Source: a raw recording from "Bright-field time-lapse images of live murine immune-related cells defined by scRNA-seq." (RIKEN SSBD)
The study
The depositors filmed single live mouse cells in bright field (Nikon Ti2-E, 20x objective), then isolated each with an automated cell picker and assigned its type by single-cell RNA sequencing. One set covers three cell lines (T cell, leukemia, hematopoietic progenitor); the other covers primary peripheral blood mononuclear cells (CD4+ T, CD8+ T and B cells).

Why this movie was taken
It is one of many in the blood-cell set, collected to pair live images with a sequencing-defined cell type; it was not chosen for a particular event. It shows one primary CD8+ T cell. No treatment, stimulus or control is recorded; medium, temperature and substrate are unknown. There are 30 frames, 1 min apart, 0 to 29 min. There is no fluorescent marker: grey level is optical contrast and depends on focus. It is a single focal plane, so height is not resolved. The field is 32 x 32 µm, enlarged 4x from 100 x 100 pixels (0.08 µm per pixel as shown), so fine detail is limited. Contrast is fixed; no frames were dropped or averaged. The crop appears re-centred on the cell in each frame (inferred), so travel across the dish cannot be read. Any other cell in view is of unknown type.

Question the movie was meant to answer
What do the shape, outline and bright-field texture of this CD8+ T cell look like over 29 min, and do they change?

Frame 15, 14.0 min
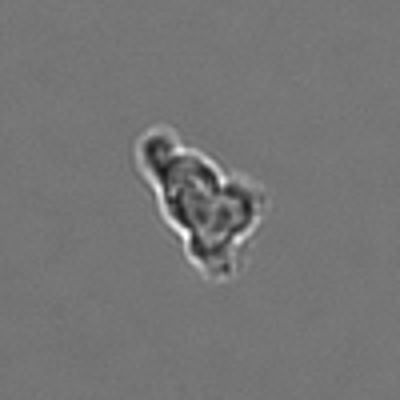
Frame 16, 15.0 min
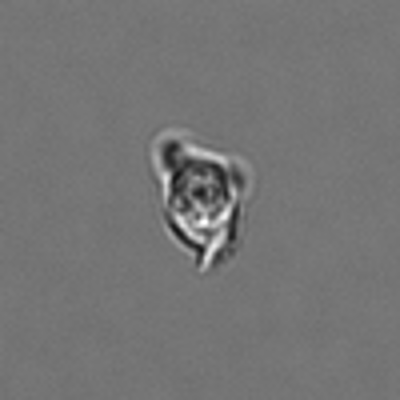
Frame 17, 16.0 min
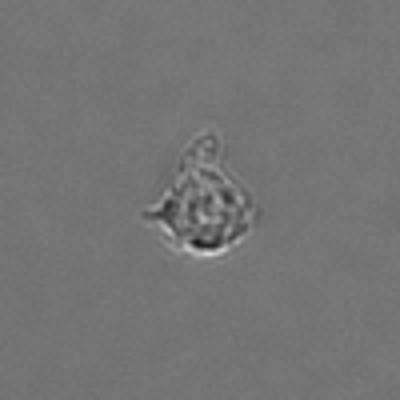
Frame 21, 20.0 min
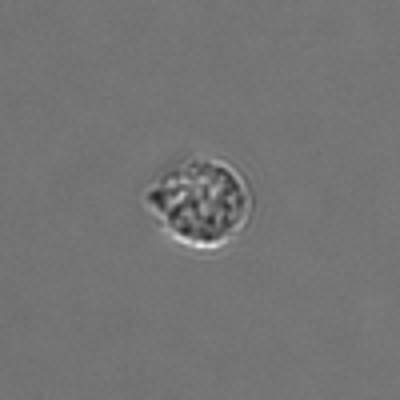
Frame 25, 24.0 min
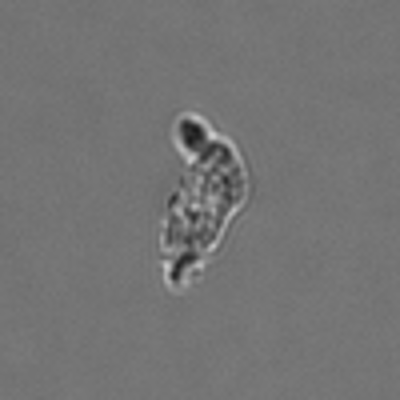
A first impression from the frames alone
The cell rounded up without first stopping, then rebuilt front and uropod along its former course. The frames show the rear lobe gone from view by 17 min and an oval to circular body at 17-21 min. The body still advanced about 9-15 µm per minute until 21 min. One slow step of about 3 µm followed, then a 14 µm long cell at 22 min and a necked rear knob by 23-24 min, on nearly the old heading. Polarity is normally read from shape, so sustained travel in a near-round state followed by recovery of heading suggests that front-rear organisation can outlast visible shape. That is inference: an external gradient, a weak current or a uropod hidden above or below the body could give the same sequence. It is a single event.

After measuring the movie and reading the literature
Rounded T cell kept moving, then lengthened again
In one film, a mouse killer T cell lost its visible tail and became compact for about five minutes while still travelling about 9-11 µm per minute, almost stalled as it lengthened, and went on along roughly its old course, but the film cannot say whether it crawled, rolled or was carried while compact.

The tests that would decide the interpretation could not be run: there are no passive beads, no 3D view, no polarity markers, and only one clear event. The one heading comparison available came out against any special memory. What follows is one event in one cell; 0 of 5 other movies show the full sequence as clearly.

The movement is real in the camera frame. Each crop carries a faint fixed background whose shift gives the distance the crop followed the cell; all 29 steps had a clear match, and a static CD8 cell reads almost zero.

The cell ran at 14-17 µm/min with a rear lobe, drew it in by 17 min, and then moved at 9-11 µm/min while compact (4 of 4 steps). It was near circular only at 20-21 min; at 17-19 min it was oval across its path, and small projections persisted. Front and rear edges moved together, as a rigid shift. Between 21 and 22 min the rear edge moved 0.6 µm while the front extended 6 µm; by 23 min a rear lobe was back. Headings were 28° before, 7° during and 2° after. So it did not stop before rounding, but it did slow.

The cause is undecided. When elongated the cell looks self-driven: its axis follows travel within a median 9°, though its tail points backward in only 17 of 24 frames, and it turned about 90° near 10 min. The compact phase is the difficulty. Compact cells travel steadily in 3 of 5 other movies, including a B cell and a CD4 cell; in plate2_13 velocity does not depend on shape. All 5 moving cells share a net rightward and downward bias (p 0.004, noticed afterwards). Slow flow or rolling could have carried this cell. Its compact-phase course lies 32-51° off the three round cells' courses, a modest point against that.

Recovery of course is unremarkable: 9 of 19 pairs of headings 8 min apart agree as well or better.

I favour a motile cell making a brief compact excursion (about 50%), then passive carriage (about 35%). Retained polarity is possible but unmeasured (about 10%).

The record says nothing of this, and its source paper was not found. The nearest paper opened describes T cells alternating run and stop modes with shape changes over minutes. A spherical state has been called non-migratory, and T cells without a stable uropod can move, with frequent turning. What remains is a single bright-field case that beads and many rounding events could decide.

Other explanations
1. Carriage by weak flow, or rolling on a slightly tilted surface, during loose contact (about 35%). For: rigid steady shift at 17-21 min; all 5 of 5 moving cells, from five plates, go net right and down (angles 78, 9, 34, 32, 51°, where 90 is down; resultant 0.92, simulated p 0.004), including round CD4 and B cells. In plate2_13 velocity is the same compact or elongated (5.6, 3.9 and 5.6, 3.7 µm/min; 19 compact steps) and its long axis does not follow travel (median 53°, 6 frames). Against: this cell's compact-phase course (about 83°) is 32-51° off those three round cells' net courses; plate1_22 loops back with its tail trailing. The p value rests on five cells and was noticed afterwards. No free passive particle was found.

2. Uropod hidden above or below the body, or front out of focus (about 10%). For: one focal plane; rim and brightness change at 16-21 min. Against: length along the path and outlined area both fall and recover. It cannot be excluded.

3. Stage drift (about 3%). A camera-fixed pattern cannot exclude it on plate 7. Against: rear edge nearly still at 21-22 min after 9 µm/min; static cell on plate 5. A particle in plate2_13 stayed within 0.5 px over 1 min, but may be dust on the optics.

4. External gradient or contact with another cell as sole cause of heading (about 2%; may coexist). A second body or broad front at 26-29 min moves on with the cell (front edge 312 to 355 µm; area up to 110 µm²). It comes after the event; if separate and passive it would favour carriage, which is unresolved.

5. Crop or registration error (under 1%).

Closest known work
Nearest paper opened: PMC9090490 (passages read). Cytotoxic T cells in 3D collagen without chemical cues switch between run and stop modes at about 150 s, with shape oscillating about every 100 s in runs; run cells are longer and thinner. Same: fast shape change tied to movement. Differs: 3D, 2-5 s sampling, motion measured from the uropod. What is left here is one bright-field case of travel with no visible uropod and a similar course afterwards; no such case appears in the passages read.

PMC2276041 (passages read): review of T cell migration in collagen; average steps of 7 µm/min, peaks to 20 µm/min, temporary activity or a spherical non-migratory state. Same: speed range, round and polarised states. Differs: there the spherical state is non-migratory.

PMC2808253 (passages read): T cells with microtubules disrupted lose a stable uropod, often bleb, still move, but turn often. Same: movement without a stable uropod. Differs: drug, human cell line, low persistence.

PMC3212573 (passages read): weakly adherent Dictyostelium glide at about 17 µm/min; suspended cells swim at about 3 µm/min. Same: fast travel with weak adhesion. Differs: organism; cells make pseudopods.

PMC10651737 (abstract only): leukocytes migrating against flow; relevant only to the flow rival. PMC12874148 (abstract only): model of Rac feedback and polarity; context only. A targeted search for directional memory was refused because the quota was spent, so the literature check on that point is incomplete.

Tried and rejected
Contrast gain on the background saturated and showed nothing. Subtracting the fixed pattern to look for a thin front at 17-21 min showed none beyond the bright lower rim and small projections, although it shows a fine arc ahead of the cell at 25 min. Subtracting the movie's mean velocity left residual correlation of 0.58 at 1 min and 0.02 at 3 min: no lasting residual memory, but the mean is not a measured drift. The second body at 26-29 min was rejected as a flow marker, since it is not shown to be passive or separate. The particle in plate2_13 could not be assigned to dish or optics.

Could processing have made it? Re-centring removes travel from view but was undone from the background; the static control reads near zero. Enlargement cannot create micrometre steps. Outline threshold alters aspect ratio (both sets given). One focal plane could hide a uropod, and 1-min sampling could miss short protrusions or stops; these remain open. The event was picked out by eye from the movie, so its rate is unknown.

